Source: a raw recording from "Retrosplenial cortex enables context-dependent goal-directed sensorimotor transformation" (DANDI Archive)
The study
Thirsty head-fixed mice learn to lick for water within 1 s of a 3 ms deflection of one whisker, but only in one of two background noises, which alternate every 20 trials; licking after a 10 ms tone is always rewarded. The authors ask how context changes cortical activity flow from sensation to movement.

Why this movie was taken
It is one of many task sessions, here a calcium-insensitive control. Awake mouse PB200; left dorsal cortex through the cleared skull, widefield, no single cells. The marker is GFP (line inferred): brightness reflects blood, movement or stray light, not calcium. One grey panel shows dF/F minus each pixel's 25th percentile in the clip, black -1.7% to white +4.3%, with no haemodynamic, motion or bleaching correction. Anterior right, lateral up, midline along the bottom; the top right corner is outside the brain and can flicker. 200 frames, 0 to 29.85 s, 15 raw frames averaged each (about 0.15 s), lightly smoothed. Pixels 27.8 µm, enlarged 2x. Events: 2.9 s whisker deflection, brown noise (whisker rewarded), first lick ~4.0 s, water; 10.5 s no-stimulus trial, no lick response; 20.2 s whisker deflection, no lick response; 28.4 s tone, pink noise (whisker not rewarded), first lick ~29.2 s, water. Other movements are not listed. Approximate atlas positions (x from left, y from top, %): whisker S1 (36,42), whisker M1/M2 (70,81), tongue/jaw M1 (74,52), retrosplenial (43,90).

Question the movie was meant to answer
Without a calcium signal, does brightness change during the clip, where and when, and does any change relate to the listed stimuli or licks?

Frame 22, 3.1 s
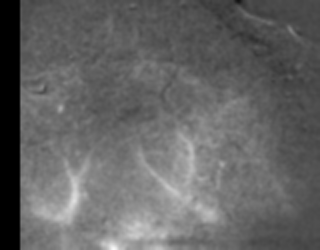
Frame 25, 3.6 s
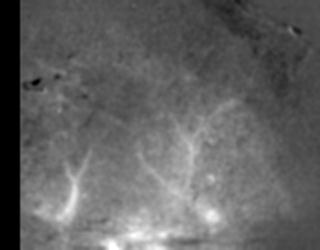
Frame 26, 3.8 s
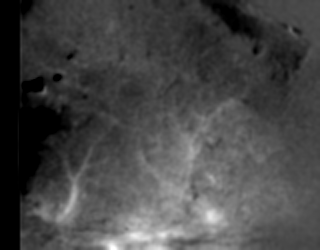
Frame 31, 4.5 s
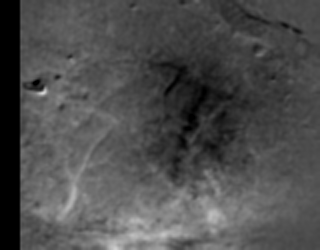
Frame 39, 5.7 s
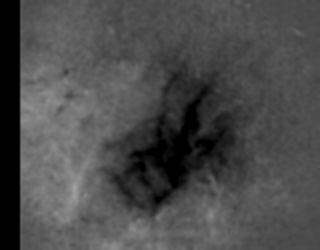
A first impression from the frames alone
One stereotyped vein-margin-artery-tissue sequence follows two whisker deflections, with and without licking. Seen: venous and midline brightening within about 0.3 s, margin darkening by 0.4-0.9 s, limb arteries dark at about 1-1.7 s, and parietal territory dark at about 2.5-4 s, after both 2.9 s and 20.2 s. The tone starts the same early steps. Only the first of the two whisker trials has a lick. Inference: an unlisted body or startle-like movement, or arousal, drives a reproducible mechanical then haemodynamic programme. Because it is time-locked and spatially ordered, trial averaging will not remove it from uncorrected dF/F and could make it look like activity flow.

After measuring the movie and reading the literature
Movement-linked blood changes sweep the cortex in order
In a mouse whose brain glow cannot report nerve activity, a four-step pattern (veins near the midline brighten, the edge dims, then front and later rear patches of cortex darken) followed three of four whisker flicks in two short clips, and a related pattern arose without a listed stimulus in one other mouse, so it most likely reflects blood flow set off by body movement, which was not filmed here.

The decisive test is missing: nobody's body movement is available here, and I had no calls left to add measurements. Movement as cause is inferred.

The pattern itself is real. In mouse PB200, whose GFP cannot report calcium, 2 of 2 whisker trials in this clip gave nearly the same film. Medial veins and midline brightened, the lateral margin dimmed, dark branching vessels appeared over anterior sensorimotor cortex, and a diffuse dark patch grew over parietal cortex. Lag-matched maps correlated at 0.72-0.96 from 0.3 to 3.9 s; the first event's block matched the second at 0.83, against at most 0.04 at onset frames 31-100. The tone reproduced the early steps before the clip ended.

Across both clips of this mouse, 3 of 4 whisker deflections and the one tone followed long enough gave the sequence, one of them weakly in its late step. The exception had no lick, but began from a brightened baseline and is not a clean still trial. In PB193 veins brightened at about 13 s with no listed event near, and dark arteries and tissue followed. That event is only a relative: an anterior dark patch preceded its veins. PB194 gave a weak partial version. A stimulus-locked full sequence was thus seen in 1 of 3 GFP mice. Small vein brightenings also occurred without the late steps.

The likely biology is familiar. Large cerebral veins lose blood early in locomotion, before arteries fill (PMC11931294), and GFP signals follow behaviour through blood absorption (PMC12119086). Sounds can evoke whole-body twitches (PMC13326863). Less venous blood would brighten GFP; arterial and tissue filling would darken it. What remains new is only the hemisphere-wide order in this mouse. Fixed-percentile subtraction cannot create that order, although F0 division can enlarge vein and margin amplitudes, 150-ms averaging limits timing, and a 30-s excerpt cannot show how common it is.

The first reader's warning must be narrowed. The paper concentrates on the first 120 ms, subtracts a 250-ms pre-stimulus baseline and reports no sensory pattern in GFP mice. Here the retrosplenial ROI, which overlaps the bright midline, rises clearly only in the frame starting 0.2-0.25 s after stimulus; the small change one frame earlier is matched in the no-stimulus trial. Whisker S1 does not lead in the main whisker trials, but it does rise early in one tone trial of the other session. Whether averaging keeps the sequence, or makes it resemble activity flow, is untested. Sorting raw 100-Hz GFP trials by filmed body movement would decide.

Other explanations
1. Licking or jaw movement alone, about 12%: first listed lick (~4.0 s) is about 0.8 s after onset and 20.2 s has no lick response, but unlisted licks or jaw opening are possible; in PB200, 3 of the 4 sequences scored fully or nearly fully come from lick trials.
2. Direct whisker-evoked haemodynamics, under 5%: whisker S1 does not lead in the two main-movie whisker events (z at most 1.1) and is bright at 1.8-2.25 s; 1 of 4 deflections lacks the sequence; the tone also evokes it. Against this exclusion, whisker S1 rises early in one tone trial (z 7.0-8.3).
3. Arousal or autonomic surge without movement, about 8% as sole cause: may drive the late steps; does not predict edge displacement.
4. Mechanical or stray-light artefact throughout, about 5% for the late steps and over 50% for the margin step: does not predict branching arteries becoming tissue patches over 2-4 s.
5. Chance or ongoing vasomotion, under 3% for the main-movie pair: second event r = 0.83 against at most 0.04 at onset frames 31-100. PB194 does show large slow global oscillations.

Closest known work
Nearest: PMC11931294 (opened): locomotion in awake mice gives an early HbT fall in large draining and meningeal veins before the arterial rise in whisker cortex. Same: fast venous loss, then slower arterial and tissue gain. Different: HbT spectroscopy, measured locomotion, a local window and no stimulus. Left as new: only the order from midline veins to anterior and then parietal cortex across one hemisphere, in 4 scored events of one GFP mouse.
PMC12119086 (opened): GFP controls respond to locomotion and gratings through haemodynamic occlusion, including in widefield; locomotion, chewing and licking move the brain. Different: averaged V1 and ACC traces, no vein-to-parietal sequence in passages read.
PMC13326863 (opened): tones elicit whisking with whole-body twitches. Supports a possible trigger only.
Not opened, search text only: PMC4181491, most dural vessels constrict during locomotion; PMC8802326, fidgeting drives haemodynamic signals; PMC9905016, sound-evoked V1 activity is predicted by small body movements.

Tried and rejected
Whisker-specific cause: disfavoured, 1 of 4 PB200 whisker trials lacks the sequence and the tone evokes it. Listed stimulus as necessary: disfavoured by one related PB193 event. Ongoing vasomotion: disfavoured for the main pair by block correlation. Onset before 0.2 s: dropped, because z of 2.2-2.8 is no larger than in the no-stimulus trial. Midline-to-parietal lagged correlation (minimum -0.58 to -0.68 at 1.8-2.7 s in GFP movies): not used, since PB194's slow global oscillation gives a similar value with zero-lag +0.68. Rigid shift: not measurable from dF/F alone. Half-rise times: computed but the output was cut off, not used.

